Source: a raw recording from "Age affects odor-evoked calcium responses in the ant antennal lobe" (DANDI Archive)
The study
The authors ask whether odour coding in the antennal lobe of clonal raider ants (Ooceraea biroi) differs between young, nurse-like adults (about two weeks) and older, forager-like adults (about two months). Living ants received five general odorants or two alarm pheromones, at 3% or 48% in paraffin oil, or the solvent.

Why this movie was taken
It is one of many recordings across odours, concentrations and ages, not chosen for what it shows. A 61-day-old worker was given 3% ethanol, a general odorant, triggered from 2.4 to 7.4 s. GCaMP6s in Orco-positive olfactory sensory neurons reports calcium in their axons in the glomeruli. Two-photon imaging of the right antennal lobe; up is lateral, right is anterior, though the picture may be rotated or mirrored. Top: mean of 4 planes 25-70 µm deep; bottom: 85-130 µm; glomeruli outside these planes are missed. Left: fluorescence; right: dF/F against the first 3 volumes (dark grey no change, brighter a rise, black a fall). 40 volumes, 1.21 s apart, 0 to 47.18 s; 0.385 µm per pixel. Aligned in x and y only, so depth shifts can cause flicker or mottling; bleaching is uncorrected.

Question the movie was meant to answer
Does calcium in the glomeruli change around the ethanol stimulus, and if so where, when and for how long?

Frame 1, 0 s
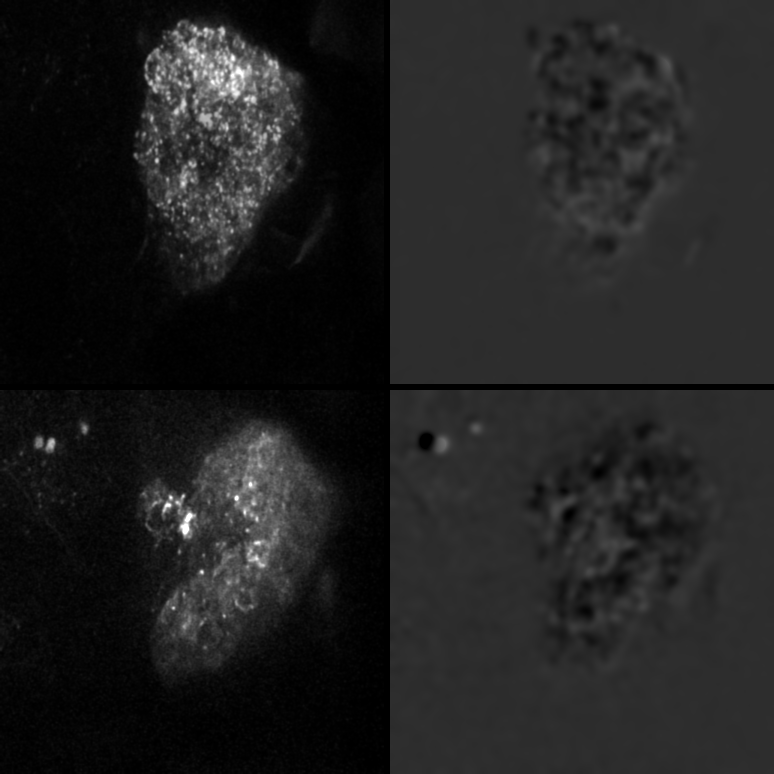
The antennal lobe is the ant's first olfactory relay. Sensory neurons in the antenna, each normally built around one odorant receptor paired with Orco, send axons here, and in this species those axons sort by receptor type into roughly 500 glomeruli. When an odorant opens the receptor channels, the neurons spike, calcium enters their terminals and transmitter is released onto projection neurons and local interneurons. GCaMP6s sits only in the Orco-positive axons, so it reports this input; the postsynaptic cells are invisible. The test is whether dilute ethanol, starting at 2.4 s, raises calcium in a particular set of glomeruli in this old, forager-age worker.

At present the lobe is at rest before odour. Axon terminals fill the superficial lobe as dense bright puncta, while the deeper neuropil is more diffuse, with some terminals outlining rounded, glomerulus-like rims and a small, intensely labelled cluster beside the main mass. That brightness probably reflects indicator amount and packing of axons as much as resting calcium. The dF/F shows only fine mixed mottling, with no glomerulus-sized rise. This frame belongs to its own baseline, and the paired dark and bright spots outside the lobe suggest slight movement rather than signalling.

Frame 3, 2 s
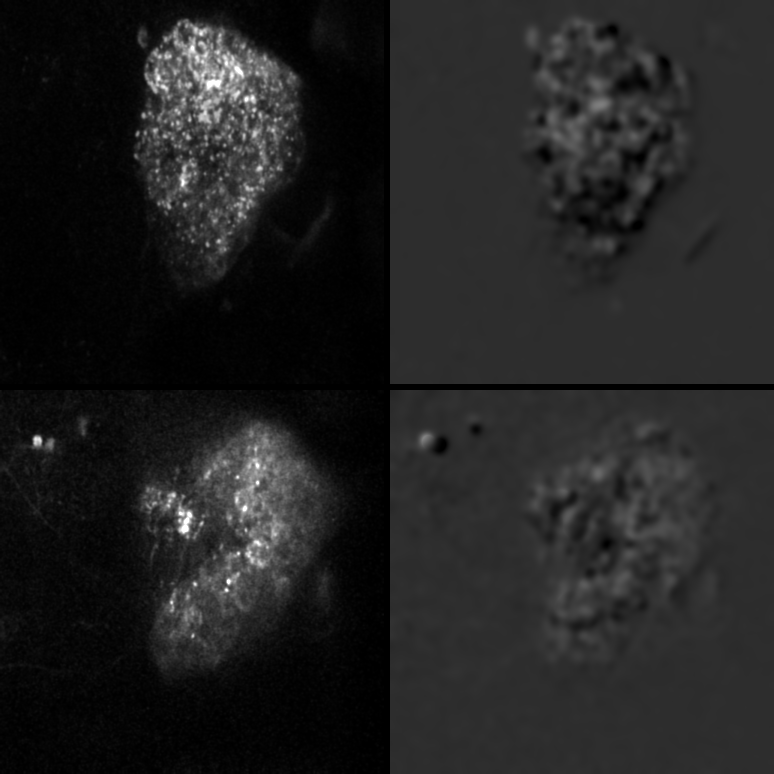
The brain probably shifted slightly in depth just as the odour valve was triggered, and the sensory terminals show no convincing ethanol response yet. The lobe was nearly unchanged at 1 s. By 2 s a different set of puncta is in view: fine axon-like processes appear beneath the bright cluster next to the deep neuropil, that cluster loses its ring-like outline, and a small labelled structure emerges at the edge of the superficial lobe. Calcium entry would brighten terminals in place and would not reveal new axons. Muscle contraction or haemolymph pumping in the living ant could move the tissue this way.

The dF/F mottling strengthens, but rises and falls sit side by side, and the paired spots outside the lobe reverse sign, as expected for displacement. The faint, broad lift in the deep neuropil is too diffuse to assign to glomeruli. Odour may still be travelling to the antenna, and because this volume belongs to the baseline, any very early response would be partly subtracted.

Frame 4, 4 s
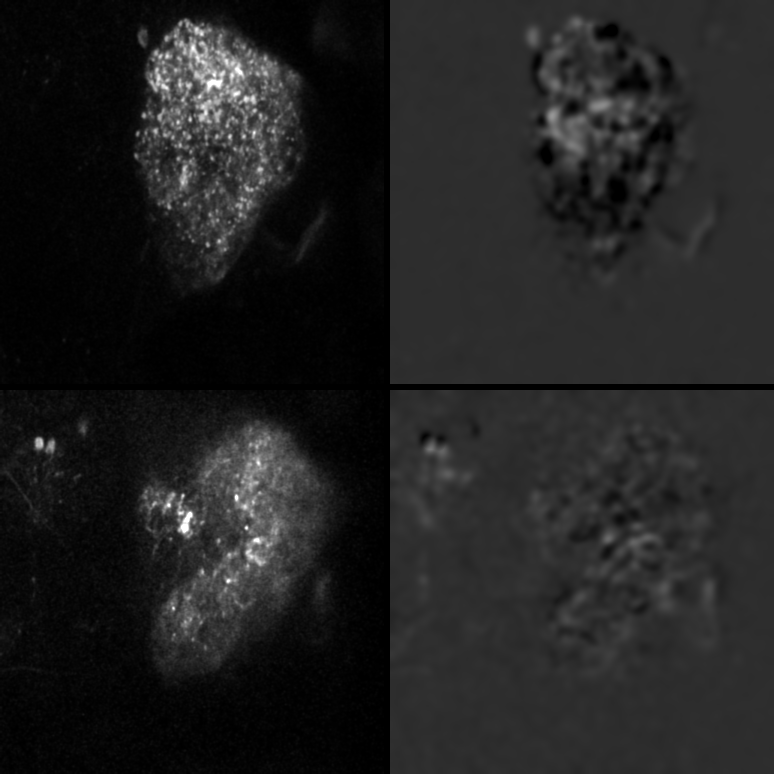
Calcium has probably begun to rise in fine GCaMP-labelled processes outside the lobe, the first change that fits the ethanol. Beside the paired bodies next to the deep neuropil, a sparse arbor of beaded processes brightens by about a third in raw fluorescence, and a beaded fibre running away from it brightens too. No matching falls surround them, as displacement would normally produce. These are not glomeruli, so they could be Orco-positive axons bound elsewhere or other cells carrying the reporter. A depth shift could still have brought them into view, so persistence is the test.

Within the lobe, a roughly glomerulus-sized superficial patch and a narrower band running inward also rise. However, both already had about two-thirds of this strength at 2 s, within the baseline itself, strong falls border them, and the terminals hardly brighten in raw fluorescence. The small structure beside the lobe also stays in view, so the superficial tissue is probably still displaced.

The deep axons give no clear response: the broad lift seen at 2 s has faded and the cluster regains its looped outline.

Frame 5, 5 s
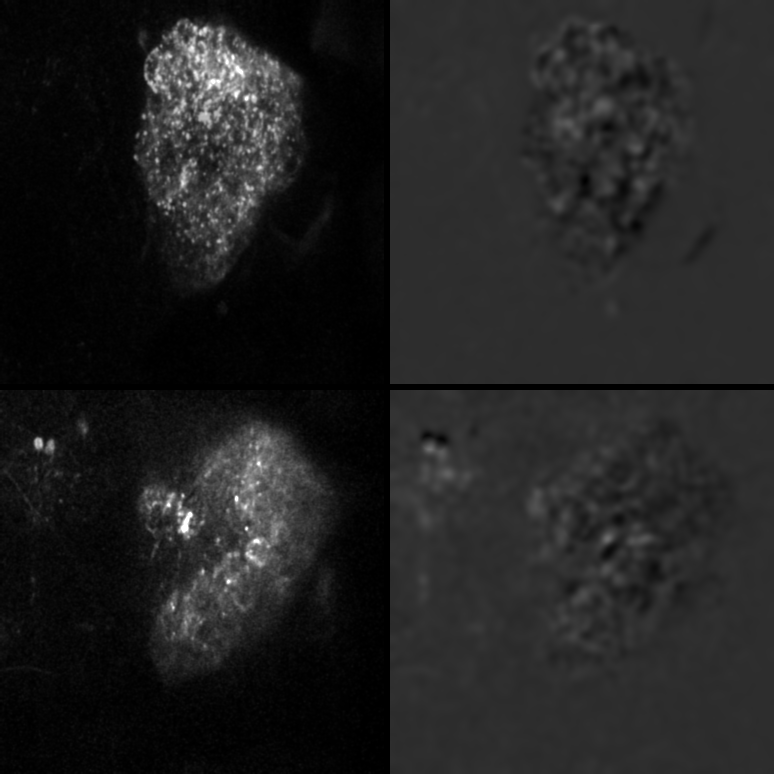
Calcium in the beaded arbor outside the deep lobe stays high while ethanol is on, although the superficial tissue has moved back toward its baseline depth. The same beads hold their places, about 40% above baseline in raw fluorescence, and the fibre leading away remains bright. A signal that outlasts this shift is more likely to be activity in these processes than a change of focus, so it is now the best candidate for a stimulus response.

The superficial patch does the opposite. It has mostly collapsed during the odour, and the bordering falls weakened with it, as expected from displacement. Receptor adaptation could dim an odour response, but it would not also cancel the neighbouring falls, and GCaMP6s usually decays too slowly to lose a strong signal so completely in one volume. The thin structure outside the lobe also flips from a rise to a fall, and a rounded rim of terminals sharpens at the lobe's edge.

A faint rise remains where the patch was, so weak input to a few glomeruli is possible, but it is no larger than the surrounding mottling. The deep glomeruli still show no clear response.

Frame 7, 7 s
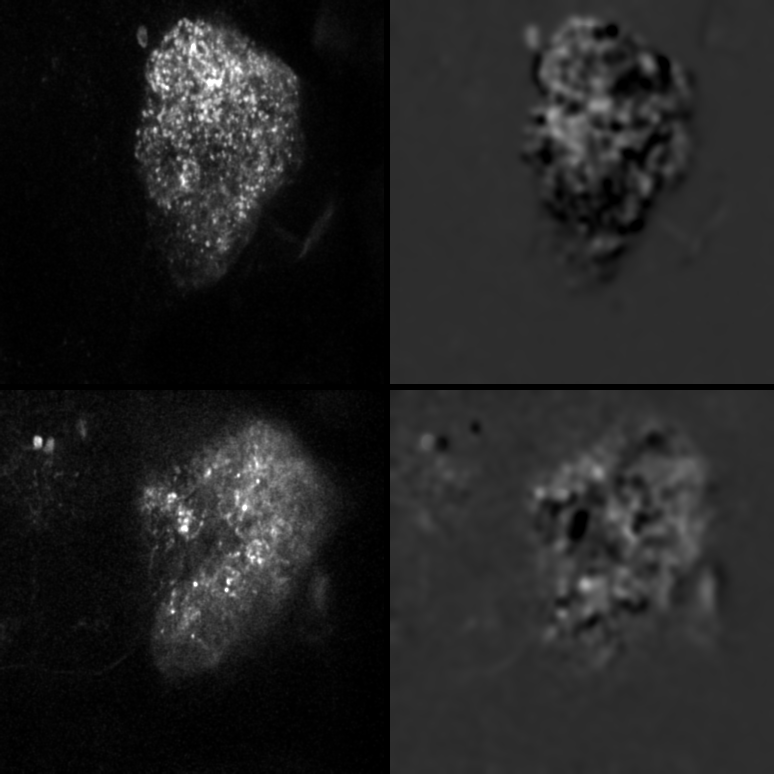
The beaded arbor outside the lobe keeps its raised calcium to the end of the ethanol pulse, still nearly 30% above baseline after about 40% at 6 s, while the brain shifts abruptly in depth again. Its beads blur with the shift, but the rise remains, as a response to the stimulus should.

The glomeruli give no such steady signal. Little changed up to 6 s; then, within one volume, the superficial lobe lost its rounded rim of terminals while the small structure just outside its edge reappeared. The deep cluster also dimmed and lost its loops, and fine processes came into view below it, much as at 2 s.

The superficial patch from 4 s returns more strongly, with falls around it and across the narrow end of the lobe. Its return with the shift, after fading while odour was on, suggests that it mainly follows tissue depth. The deep neuropil brightens broadly along the side away from the cluster, but a structure outside the lobe rises too, which favours displacement. Weak calcium entry into glomerular axons could still be hidden underneath; a rise that persisted once the tissue settled would be better evidence.

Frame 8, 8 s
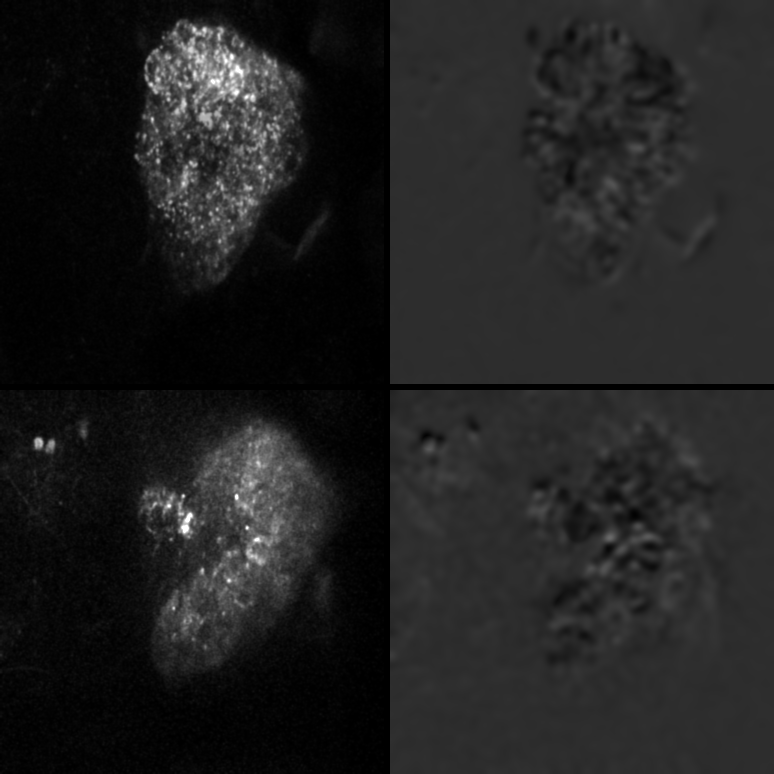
The beaded arbor outside the lobe is losing its calcium signal now that the ethanol pulse has ended: it is still about 15% above baseline, roughly half its value a volume earlier. This gradual decline, continuing as the brain springs back toward its resting depth, fits clearance of calcium and decay of GCaMP6s, and supports a real response to the stimulus.

The glomerular terminals show no response left behind. Within one volume the superficial lobe regains its rounded rim of terminals and loses the small structure outside its edge, while the deep cluster recovers its loops and the fine processes below it mostly disappear. The superficial patch has gone, its place now flat or slightly below baseline, the deep lift has faded to almost nothing, and the surrounding falls shrank too. A strong calcium response would probably leave some trace and would not cancel the falls. The 4 s and 7 s patches were therefore most likely displacement, though weak, brief input cannot be excluded.

Fine alternating rises and falls remain among the bright deep terminals, but the paired bodies outside the lobe show the same pattern, pointing to a small residual shift.

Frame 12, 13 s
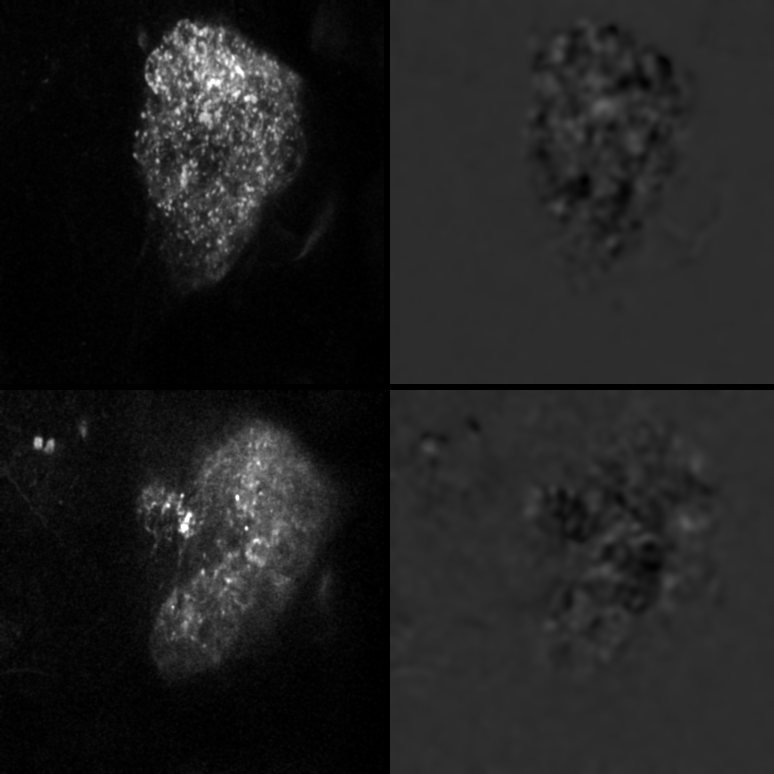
The beaded arbor outside the lobe has returned to rest: its calcium signal was about 9% above baseline at 10 s, gone by 11 s and slightly below by 13 s. A response that starts by 4 s, lasts through the ethanol pulse and takes about 4 s to fade is what GCaMP6s should show for activity driven by the stimulus. The slight undershoot is probably bleaching or slow drift.

The glomerular terminals still show no clear odour response, and the brain stays fairly steady apart from small residual shifts. The superficial rim of terminals persists and the 4 s and 7 s patch does not return.

One deep spot deserves watching. Near the outer side of the neuropil, away from the bright cluster, a faint rise becomes more compact by 11 s and is still there at 13 s. Delayed or spontaneous calcium entry is possible, but the raw fluorescence hardly changes there, falls deepen among neighbouring terminals, and fine processes beneath the cluster have come into view again, so slow depth drift is likelier. A small superficial rise at 12 and 13 s is similarly ambiguous.

The lasting fall between the cluster and the lobe is explained most simply by displacement, perhaps with bleaching.

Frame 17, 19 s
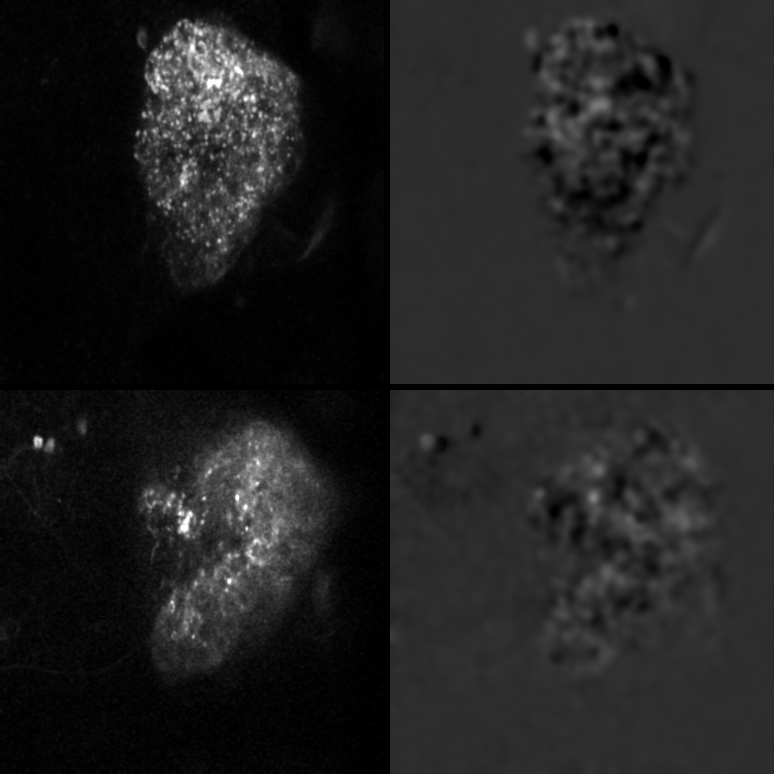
The sensory terminals still show no clear ethanol response 8 to 12 s after odour off, and the brain has probably moved again, abruptly, between 18 and 19 s. Until then the superficial lobe was quiet. At 19 s rises and falls strengthen together across it in nearly the same arrangement as at 4 and 7 s, though weaker, and the small structure outside its edge brightens. Deeper down, puncta come into view along the middle of the neuropil and a long, fine process appears near its narrow end. With no odour present, movement alone therefore reproduces the earlier superficial pattern.

The beaded arbor outside the lobe does not brighten with this shift. That strengthens the case that its rise during the pulse was calcium rather than displacement.

Striped rises and falls at the deep narrow end at 15 s, gone by 16 s, also fit a brief displacement.

The outer deep spot persists. A compact rise beside the cluster grows steadily from about 15 s to 18 s, before the abrupt shift, and is unchanged by it. Slow calcium entry is possible there, but it sits on one punctum newly visible in raw fluorescence, so slow drift could also explain it.

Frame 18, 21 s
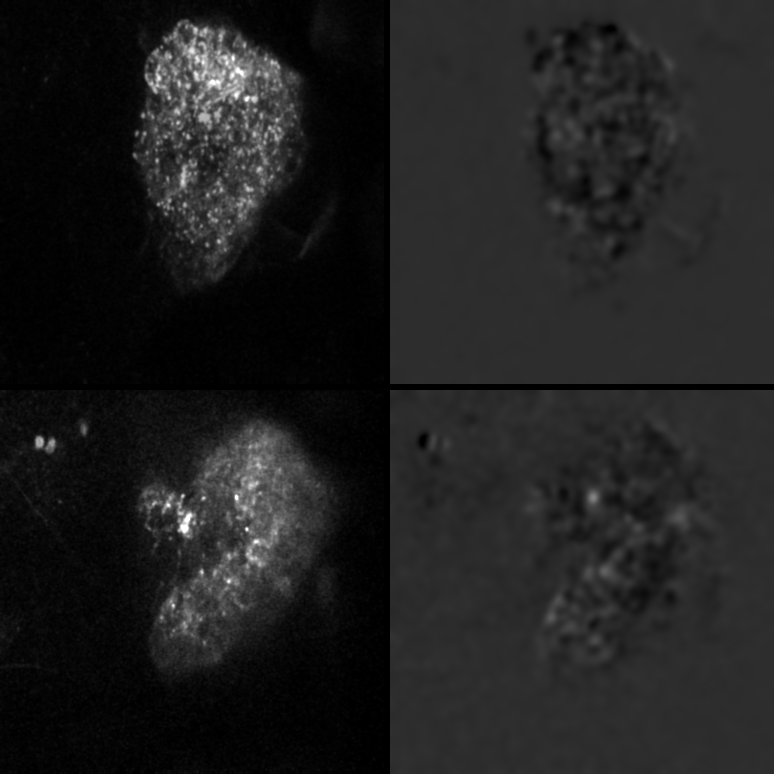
The brain has sprung back toward its resting depth within one volume, and the sensory terminals still show no clear odour response 13 s after the ethanol ended. The superficial lobe regains its rounded rim of terminals and the small structure outside its edge almost vanishes. Deeper down, the cluster recovers its loops and most of the long, fine process leaves view. Rises and falls shrink together in both depths, which supports movement as the cause of the 19 s pattern.

Two deep spots outlast this rebound: the compact rise beside the cluster and, smaller now, the outer one. That slightly strengthens the case for slow, spontaneous calcium entry. However, the first sits on a single small punctum, and the paired spots outside the lobe still show a residual shift, so incomplete return remains plausible. Its appearance long after odour off argues against a direct ethanol response.

Falls now outweigh rises superficially, probably from residual displacement and some bleaching.

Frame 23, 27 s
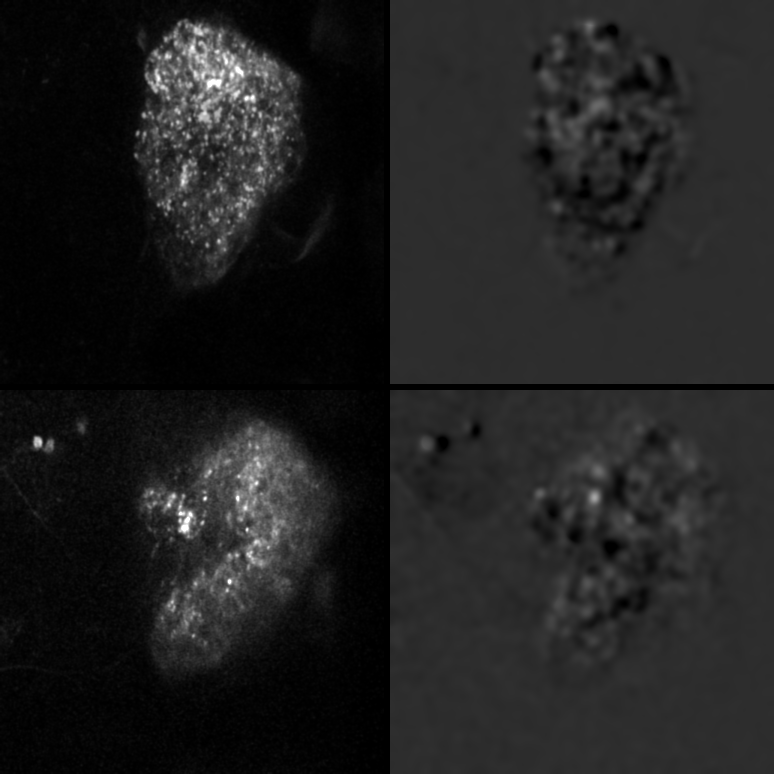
The sensory terminals still show no clear ethanol response almost 20 s after odour off, and the brain probably shifted again between 25 and 27 s. Until then the superficial axons stayed quiet, slightly below baseline. A brief shift at 23 s brightened structures outside the lobe and was gone a volume later. By 27 s superficial rises and falls have strengthened together, and the small structure outside the lobe's edge is back. Deeper down, the cluster loses its loops, the long, fine process re-emerges, and the paired spots reverse sign, repeating the 19 s pattern with no odour present.

The compact rise beside the cluster holds its place throughout, including across these shifts. This makes slow, spontaneous calcium entry more plausible than before. However, it still sits on one punctum, probably too small for a whole glomerulus, and slow drift could have brought that terminal into view. The outer deep rise is fainter and more diffuse, so its case weakens.

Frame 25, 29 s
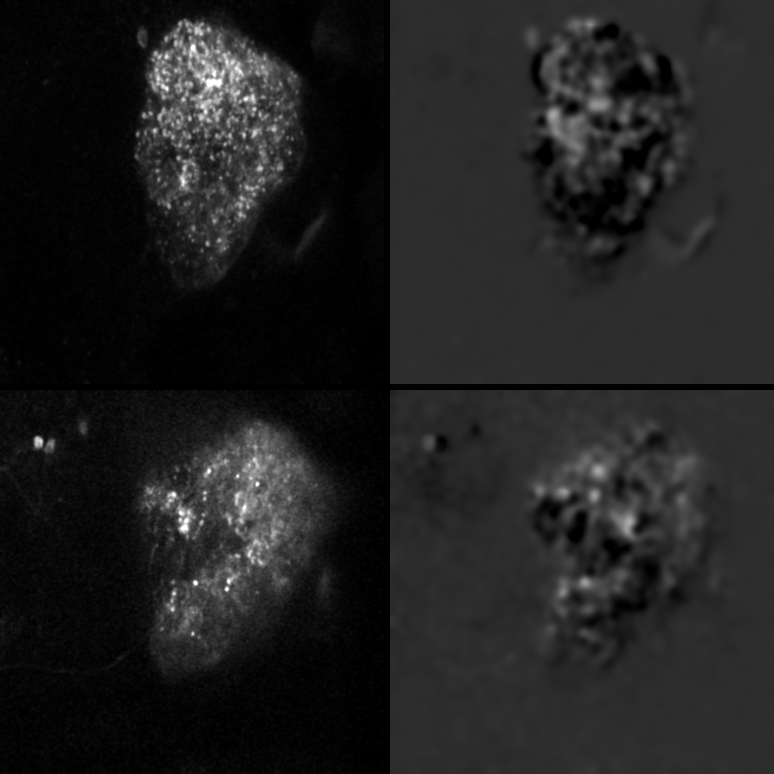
The brain keeps moving away from its resting depth, now progressively over three volumes, and the sensory terminals still give no clear ethanol response about 22 s after odour off. Superficial rises and falls deepen together. The small structure beside the lobe and the thin process on its other side also brighten, although neither is glomerular. Deeper down, the cluster dims, fine processes beneath it become clearer, and new puncta appear near the narrow end.

The most telling change is the return of a superficial patch where the 4 s and 7 s candidate appeared, at similar strength and again with strong falls across the narrow end. Its reappearance without odour strongly supports displacement as the source of those earlier patches. The beaded arbor outside the lobe stays dim throughout, unlike during the pulse.

The compact rise beside the cluster hardly changes during this large shift; it only looks less prominent because its neighbours strengthen. That makes slow, spontaneous calcium entry into one terminal more plausible, though slow drift remains possible. A new rise in the middle of the deep neuropil grows over 28 and 29 s, but alongside the shift, so tissue depth probably explains much of it.

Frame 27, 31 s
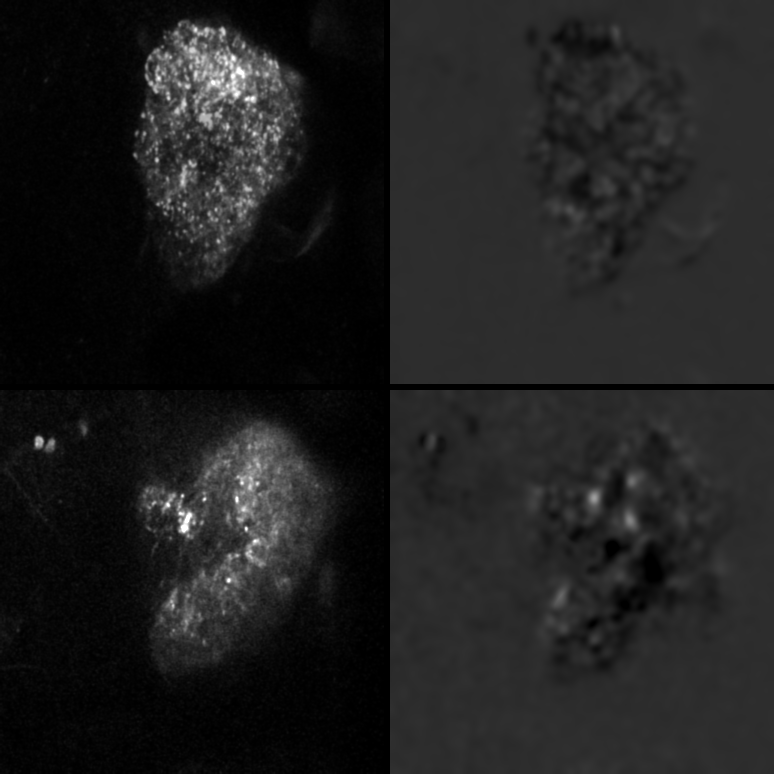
The brain has sprung back close to its resting depth between 30 and 31 s, after holding its displaced position for one more volume, and the sensory terminals show no clear odour response about 23 s after the ethanol ended. The superficial patch stayed strong at 30 s, then disappeared together with the surrounding falls as the lobe regained its rounded rim of terminals and the small structure beside it faded. GCaMP6s decay would not erase rises and falls together this fast, so this again ties the patch to tissue depth.

The deep axons settle less completely. The cluster recovers its loops and most of the long process leaves view, but strong falls remain in the neuropil opposite it. The compact rise beside the cluster dips only slightly at 30 s and is much the same at 31 s, so it does not follow the rebound; slow, spontaneous calcium entry or a slow, one-way drift would both fit. The mid-neuropil rise survives, smaller; part of it therefore follows tissue depth, and slow spontaneous calcium or incomplete return could explain the rest.

